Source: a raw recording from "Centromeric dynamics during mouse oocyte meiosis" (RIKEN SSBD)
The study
Confocal time-lapses of mouse oocytes in meiosis, covering SUMO, PIAS ligases, Sgo2 and PP2A at centromeres, and centromeric cohesion.

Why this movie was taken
It is one of many recordings, not selected for what it shows, so it may be uneventful. The oocyte expresses tagged SUMO2 in its conjugatable (gg) form, going by the folder name; sister recordings use non-conjugatable (ga) SUMO2 or SUMO3, or UBC9, the SUMO-conjugating enzyme. Green is the tagged SUMO; magenta is unnamed here, probably H2B-mCherry (chromosomes). Single panel, a maximum projection of 10 planes 2.7 µm apart, so depth is lost and overlapping objects may merge. 0.085 µm per pixel, field 30 µm. 15 frames about 9.41 min apart, 0 to 131.7 min from the start of recording; the meiotic stage at the start is not recorded. It is one of two recordings in the session, probably consecutive parts. Smoothed, gamma 0.8, one fixed contrast per channel, so a weak channel can show mostly background; bleaching uncorrected. Whole-field jumps are probably microscope re-centring. No treatment is stated.
Question the movie was meant to answer (inferred): where is conjugatable SUMO2 in the oocyte relative to the chromosomes, and does this change over time?

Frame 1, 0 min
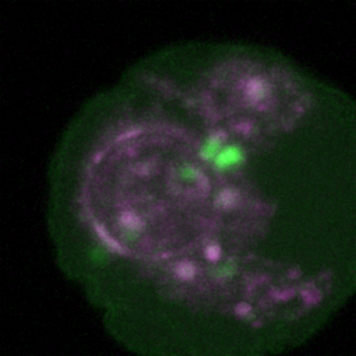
The system is a mouse oocyte in meiosis I. Oocytes wait in prophase with an intact nucleus, the germinal vesicle, until it breaks down and the chromosomes condense and attach to a spindle. SUMO2 is a small protein that UBC9, often helped by PIAS ligases, attaches to other proteins; this gg form can be conjugated, so its signal mixes free and attached SUMO2. The recording asks where that pool sits relative to the chromosomes, and whether this changes.

The oocyte appears to be still in prophase. Tagged SUMO2 fills a large rounded compartment, over 25 µm wide, and stops sharply at a darker surround, as expected for an intact germinal vesicle that concentrates SUMO2. The chromatin (presumed H2B) lines a sphere of about 11 µm, most likely the nucleolus, and extends beyond it as diffuse masses with compact spots, probably chromocentres. The brightest SUMO2 lies in two neighbouring bodies, each 2–3 µm across, beside chromatin but largely separate from it; fainter foci lie elsewhere. These could be SUMO-rich nuclear bodies or aggregates of overexpressed protein. SUMO2 is also raised on every bright chromatin spot and along the perinucleolar rim, too regularly for chance overlap in the projection. In other mouse oocytes SUMO likewise marks pericentromeric heterochromatin and this rim (PMC9194678). The nuclear border is shallowly indented, which might precede breakdown, but one frame cannot show that.

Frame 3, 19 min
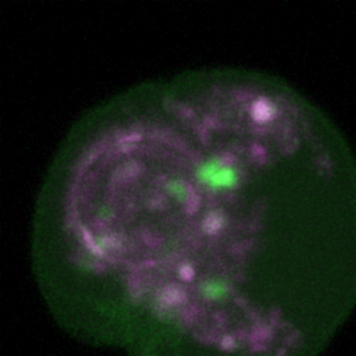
The oocyte stays in prophase over these 19 minutes. SUMO2 remains enclosed by a sharp nuclear border, the chromatin still lines the nucleolus, and the diffuse masses have not condensed into separate chromosomes.

The nuclear envelope is flexible, however. The dents along its nucleolar side shift position by 9 min and are mostly gone by 19 min, when a shallow notch lies elsewhere along the border. This weakens my earlier idea that the indentation might precede breakdown. In other mouse oocytes, cytoplasmic actin and microtubules make the envelope fluctuate, which probably applies here too.

The two large SUMO2 bodies persist as neighbours without clearly fusing. Their apparent overlap changes, as expected if they shift or the nucleus turns. A smaller SUMO2 focus among the chromatin away from the nucleolus becomes brighter, as does one chromocentre, in SUMO2 as well as in chromatin signal. SUMO2 recruitment or chromatin compaction could explain these gains, but so could movement between the widely spaced planes. The SUMO2-rich bodies therefore last at least tens of minutes.

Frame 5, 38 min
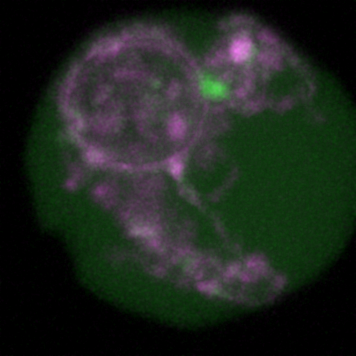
The oocyte is still in prophase, but its SUMO2 may be moving from nuclear bodies and chromatin into the nucleoplasm. The two bright bodies lose the gap between them by 28 min and form one smaller, dimmer mass by 38 min. The fainter foci over the nucleolus and among the chromatin away from it persist at 28 min, then nearly vanish, and the brightest chromocentre loses about half its SUMO2 excess while its chromatin signal rises. Meanwhile diffuse nuclear SUMO2, which had been steady, brightens by roughly a fifth to two fifths, most strongly in the dimmest parts of the nucleus. Deconjugation by SUMO proteases or breakup of the bodies could release SUMO2 this way. The nucleus also shifts abruptly between 28 and 38 min, so a change in sampled depth could contribute to the loss of small foci, but it explains a brightening of the whole nucleoplasm less well. My claim that the bodies last tens of minutes now holds firmly only for the main pair.

The chromatin also looks more sharply organised: a nearly complete shell surrounds the nucleolus, and a thin strand runs from a perinucleolar spot toward the distant mass. This could be early condensation or better focus. The sharp SUMO2 border, despite a new notch, indicates that the envelope still holds.

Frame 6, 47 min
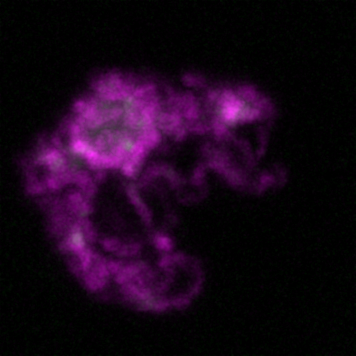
The oocyte has left prophase: germinal vesicle breakdown, which commits it to meiosis I, occurred within this single 9-minute interval. The sharp nuclear border has gone, and SUMO2 around the chromatin has fallen to near background. Once the envelope becomes permeable, soluble SUMO2 can disperse through the much larger cytoplasm, so this loss need not mean degradation. The large SUMO2 body is no longer seen; it may have dissolved or left the imaged planes.

Two weaker SUMO2 pools stay behind. One fills the inside of the perinucleolar chromatin shell and is relatively strongest at its centre, where chromatin is weaker than at the rim, so it is most likely SUMO2 retained in the nucleolar core rather than on chromatin. The other is patchy and sits on the chromatin, including beside the brightest chromocentre and around the shell. Because these patches do not simply follow chromatin brightness, they probably mark a chromatin-bound, conjugated fraction exposed as the soluble pool clears.

The chromatin is brighter and thicker, consistent with condensation, but not yet resolved into separate chromosomes. Its shell has shrunk from about 12 to 7 µm, suggesting nucleolar disassembly. The sharper chromatin at 38 min may therefore have been early condensation.

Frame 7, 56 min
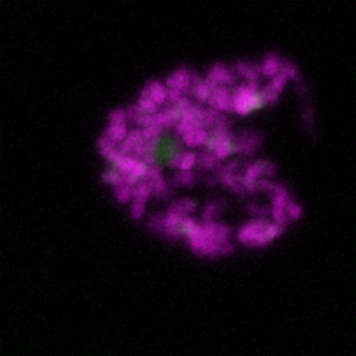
The oocyte is now turning its chromatin into individual chromosomes and drawing them together. The smooth masses have become bright, lumpy, finger-like segments, as expected when condensin compacts the bivalents, though neighbours still overlap. The chromatin territory shrinks from about 22 × 20 to 17 × 17 µm, and the nucleolar shell is no longer recognisable, consistent with nucleolar disassembly. Early spindle microtubules or actin could be pulling the chromosomes inward, but neither is labelled. One faint chromatin strand trails several micrometres from the cluster, perhaps a stretched arm or chromatin tethered to envelope remnants.

SUMO2 stays weak and patchy on the chromosomes, including beside the brightest chromocentre, so this bound fraction outlasts the soluble pool. The patches could be pericentromeric, but no centromere marker tests that.

A dim, round SUMO2 body, about 2 µm across, now sits in a chromatin-poor gap near the former shell. Because SUMO2 filled the shell's interior at 47 min, this is most likely the nucleolar core contracted into a compact remnant, although a leftover prophase body cannot be excluded.

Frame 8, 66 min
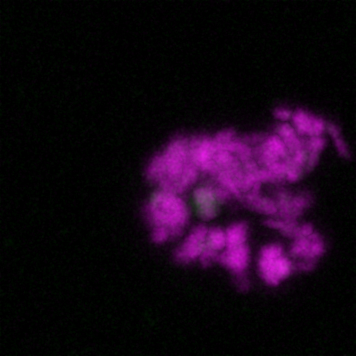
The oocyte continues to compact and gather its chromosomes into a ring-like cluster. The chromatin territory shrinks again, from about 17 × 17 to 15 × 16 µm, more slowly than just after breakdown, and the lumpy segments merge into thicker masses, with one compact block standing apart. Early spindle microtubules probably help draw them in, though the spindle is unlabelled. The trailing strand is shorter and more distinct, as expected if a chromosome arm is condensing or recoiling; simple detachment from the envelope would not by itself explain the shortening.

The SUMO2 body persists in the central gap, so it is a lasting structure. It now overlaps weak chromatin signal, through contact or merely in projection.

Chromosomal SUMO2 becomes more even. The bright patches fade, and the one beside the chromocentre is no longer evident, but a weak veil over the chromosomes keeps about the same brightness. Local deconjugation, spreading or a change in depth could explain the loss of patches; bleaching would have dimmed the veil too. The patches are therefore less stable than I suggested, while a broader chromosomal pool remains.

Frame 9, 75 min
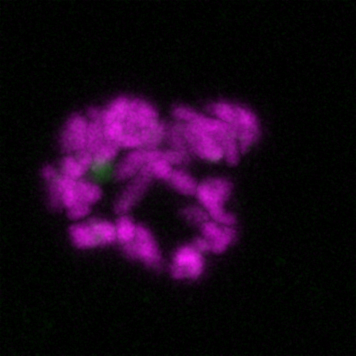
The oocyte's chromosomes have stopped closing in and now spread modestly apart as separate pieces become clearer. Their territory widens from about 15 to 18 µm while its height barely changes, and several keep their relative positions around a larger central gap. In other mouse oocytes, microtubules first form a spherical spindle and chromosomes move along its surface into a ring-shaped prometaphase belt (PMC12457643). That may be starting here, but the spindle is unlabelled, and turning of the cluster could also widen its projection. Rod-like segments, one about 4 µm long, suggest continued bivalent condensation. The trailing strand is no longer visible, so it may have recoiled, or left the imaged planes.

The SUMO2 body stays beside the same chromatin block but now lies mostly clear of chromatin. The overlap at 66 min was therefore probably projection or brief contact. The body is narrower, about 1.7 µm, but not dimmer, so it is contracting. A faint SUMO2 veil still covers most chromosomes, with brighter patches midway along that rod and at one mass's tip, so a small bound fraction probably persists.

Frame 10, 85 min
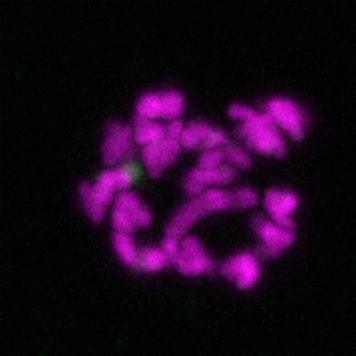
The oocyte is resolving its chromosomes into separate bivalents while the group keeps loosening. Dark gaps now divide masses that were fused at 75 min, exposing short blocks, bent rods and a curved thread about 8 µm long, which could be one extended bivalent or two end to end. Condensin-driven compaction probably sharpens them, while spreading separates them. The territory widens by about 1 µm in both dimensions, with chromosomes on the far side from the SUMO2 body moving outward most. Growth both ways makes simple turning a weaker explanation and fits chromosomes being pushed apart by an expanding, unlabelled microtubule ball, although no orderly belt has formed.

The SUMO2 body is smaller, about 1.4 µm, yet its peak is brighter than before, so it is still contracting rather than simply fading; its total signal falls only slightly. It overlaps the tip of a neighbouring chromosome, and the recurring overlap makes loose contact more plausible than I suggested. A SUMO2 patch persists on what is probably the same rod, and others sit on a few chromosomes, above a faint veil over the bivalents generally. Chromosomal SUMO2 is therefore both broad and locally enriched.

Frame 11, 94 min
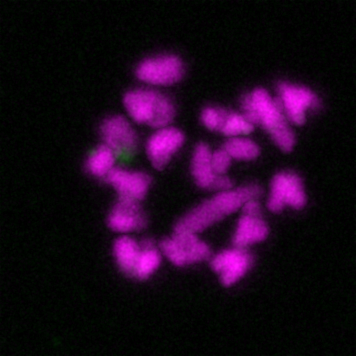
The oocyte's chromosomes keep moving apart and now form about 18 distinguishable bodies, close to the 20 bivalents a mouse oocyte should have. The territory grows by almost 3 µm along one axis, to about 20 × 20 µm, while the other barely changes. Most of this comes from one side, where three fused masses separate and the outermost block moves away from its neighbours. Outward pushing by the unlabelled microtubule ball, probably aided by kinesins on the chromosome arms, would fit, but there is still no belt.

Compaction also continues. The curved thread becomes a straighter, smoother rod of about 7–8 µm, so one extended bivalent now seems more likely than two joined end to end; tension or stiffening could straighten it.

The SUMO2 body now dims for the first time: its peak falls by about a third and its total signal by nearly half, while it stays among the same chromosomes. The simultaneous slow narrowing favours dissolution over bleaching, though depth still matters. The SUMO2 patch on the bent rod, now a two-lobed block, is dimmer but still stands out, and another faint patch sits near the end of a chromosome beside the body, where mouse centromeres lie, but no marker confirms that.

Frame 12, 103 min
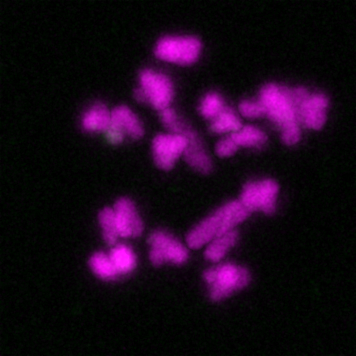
The oocyte is still spreading its bivalents, and the group has opened into two loose sets. The territory grows from about 20 × 20 to 21 × 23 µm, and the chain of chromosomes on the SUMO2-body side breaks, leaving a chromatin-poor gap about 4 µm wide. This is unlikely to be anaphase: it is only about an hour after breakdown, whereas mouse oocytes usually need many hours to reach anaphase I, and the pieces still look like whole bivalents. Outward pushing by the unlabelled microtubule ball remains the likeliest cause, perhaps clearing chromosomes from its middle.

The long rod now looks shorter, about 6 µm, with a cleaner end. Compaction could explain this, but so could tilt or overlap with the block at its other end.

The dim SUMO2 body shifts about 2 µm away from the gap and overlaps one of two neighbouring chromosomes; a faint patch on the other also seems to travel with it. The outermost block on that side, well away from the body, moves about as far, so this co-movement may only reflect the shared movement of the set and does not by itself show attachment. The patch on the two-lobed block across the gap persists.

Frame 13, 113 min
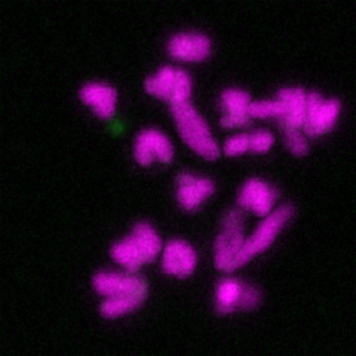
The oocyte's bivalents now move more independently, and the two loose sets seen at 103 min do not persist. A block on the gap's edge appears to travel almost 4 µm into it, with a neighbour following by about 3 µm; growing microtubules and motors probably drive this, though identities are inferred from shape and position. My suggestion that chromosomes were clearing the middle therefore looks wrong. The territory still expands slightly, to about 22 × 24 µm, without a belt.

Chromosome architecture is clearer: notched, two-lobed blocks and smooth rods fit compact bivalents. The long rod, now away from the block at its end, measures about 7 µm, so its apparent shortening was mainly tilt or overlap.

The SUMO2 body's two neighbours separate, and it stays near one chromosome's tip, now almost clear of chromatin. Attachment to both is thus unlikely; loose association with one remains possible. The SUMO2 veil on the chromosomes is now very faint. Weak patches remain, the clearest on the same two-lobed block that carried one earlier and a fainter one on a lobe of the notched bivalent near the body.

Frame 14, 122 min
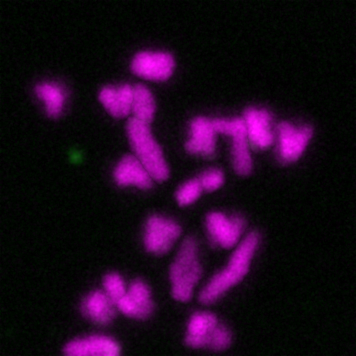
The oocyte is still spreading its bivalents individually. After allowing for a shift shared by the whole group, the outermost chromosome near the SUMO2 body moves about 3 µm, and one at the opposite end moves outward about 2 µm until the field edge cuts it. The territory reaches about 26 µm along its longer axis. The crowded cluster resolves into separate blocks, giving roughly 20 pieces, as expected for 20 bivalents. One two-lobed bivalent tilts and shows a clearer waist, while the notched one turns or tilts against a neighbouring rod. Growing microtubules and motors probably drive these movements, but there is still no belt. The isolated long rod remains near 7 µm, so shortening along its length has slowed or stopped.

The SUMO2 body now sits alone, about 3.5 µm from the nearest visible chromosome, because its former partner left it. Even loose attachment now looks unlikely; it is probably a free remnant body. It has narrowed to about 1 µm without dimming at its peak, so it is still shrinking. SUMO2 on most chromosomes is almost undetectable, but the bivalent cut by the field edge keeps a clear local patch, which resists the loss seen elsewhere.

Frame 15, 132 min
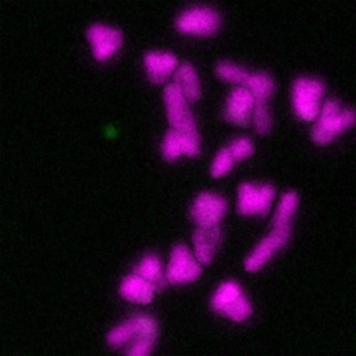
The oocyte is still in early prometaphase, about 85–95 min after breakdown, and its bivalents keep dispersing, now mainly along one axis. After allowing for a drift shared by the whole group, the outermost chromosome near the SUMO2 body moves outward by about 2 µm and those at the two far ends separate further, so the group spans the whole 30 µm field while its width barely changes. An elongating microtubule array could stretch it this way, but the spindle is unlabelled and chromosomes are cut off at the edges. No clear belt has formed by the end of this recording.

Some bivalents also turn: the notched one now looks like a four-cornered block, as chiasma-linked homologues can, while the long rod stays near 7 µm.

The SUMO2 body, little changed, lies still farther from any visible chromosome, supporting a free remnant. Most chromosomes carry no more than a trace of SUMO2, but the edge-cut bivalent still has its patch. Over the recording, SUMO2 therefore went from filling the nucleus to two retained pools: a chromosomal one, patchy and then faint, that has almost gone, and a probable nucleolar one that shrank to this body. The body's steady peak over the last half hour makes bleaching an unlikely main cause of the chromosomal loss.

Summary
The mouse oocyte leaves prophase arrest and enters prometaphase I. Until 38 min, an intact nucleus holds the tagged SUMO2, both diffuse and in bright bodies, while chromatin (presumed H2B) surrounds the probable nucleolus. Between 38 and 47 min the nucleus breaks down and most nuclear SUMO2 disappears, probably because the soluble pool disperses into the cytoplasm. Two weak pools remain: patches on the chromatin, and SUMO2 filling the inside of the perinucleolar chromatin shell. From 47 to 66 min the chromatin condenses and gathers inward, shrinking from about 22 × 20 to 15 × 16 µm, and the nucleolar shell disappears. From 75 min the chromosomes resolve and spread, reaching about 20 pieces at 122 min, as expected for 20 bivalents, and spanning the 30 µm field by 132 min. Condensin probably compacts them while growing microtubules and motors move them, but neither is labelled. No belt or anaphase forms. Chromosomal SUMO2 fades gradually to a trace, except for a lasting patch on one bivalent, and a round SUMO2 body shrinks from about 2 to 0.9 µm and ends up away from chromosomes.

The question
The movie answers this partly. SUMO2's distribution clearly changes. At 0–38 min it fills the nucleus, with its brightest bodies beside chromatin and a weaker enrichment on the chromocentres and perinucleolar rim. At 47 min it is on chromatin as local patches, including near the brightest chromocentre, and inside the former nucleolus. From 56 min a compact body lies among the chromosomes, which carry patches and then, from 66 min, mainly a faint general veil. By 122–132 min the body lies free and the veil is almost undetectable, though a patch remains on an edge-cut bivalent. The movie cannot show whether the patches are centromeric or conjugated, because it has no centromere marker or direct comparison with ga SUMO2. Fixed contrast and projection could hide weak pools, and some of the late veil could be bleed-through. Bleaching is a weaker explanation, because nuclear SUMO2 did not fall before breakdown and the body kept its peak brightness while shrinking in the last half hour.

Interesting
1. The SUMO2 body seen from 56 to 132 min is probably a shrinking nucleolar remnant. SUMO2 fills the perinucleolar shell at 47 min, and a sister oocyte shows the same sequence of filled sphere, compact body and shrinkage away from chromosomes; another loses its SUMO2-filled sphere without leaving a body. I favour a nucleolar origin moderately, because the step from 47 to 56 min is one interval and overexpression could contribute. Co-image fibrillarin or another nucleolar protein, and check endogenous SUMO2/3.

2. SUMO2 bodies and chromocentres dim while nucleoplasmic SUMO2 brightens at 28–38 min, just before breakdown. Two sister oocytes also brighten in their last prophase frame, so a real release is more likely than a focus change alone. SUMO proteases or cell-cycle kinases might cause it. My confidence is moderate for the change and low for the cause. Use finer full-depth imaging with SENP or CDK1 inhibition, and compare ga SUMO2. The bodies need not be PML bodies, which are thought to be absent from normal mouse oocytes (PMC9194678).

3. A SUMO2 patch probably stays on one two-lobed bivalent from 75 to 132 min while SUMO2 on the others fades, which suggests a locally protected conjugate. I am fairly sure a patch is there but less sure of the bivalent's identity across frames. Label centromeres and specific chromosomes, and image SUMO2 at higher sensitivity. Separately, one rod stays near 7 µm from 94 to 132 min and bends near its middle at the end; I moderately favour a single large bivalent, which MLH1 sites and FISH could test.

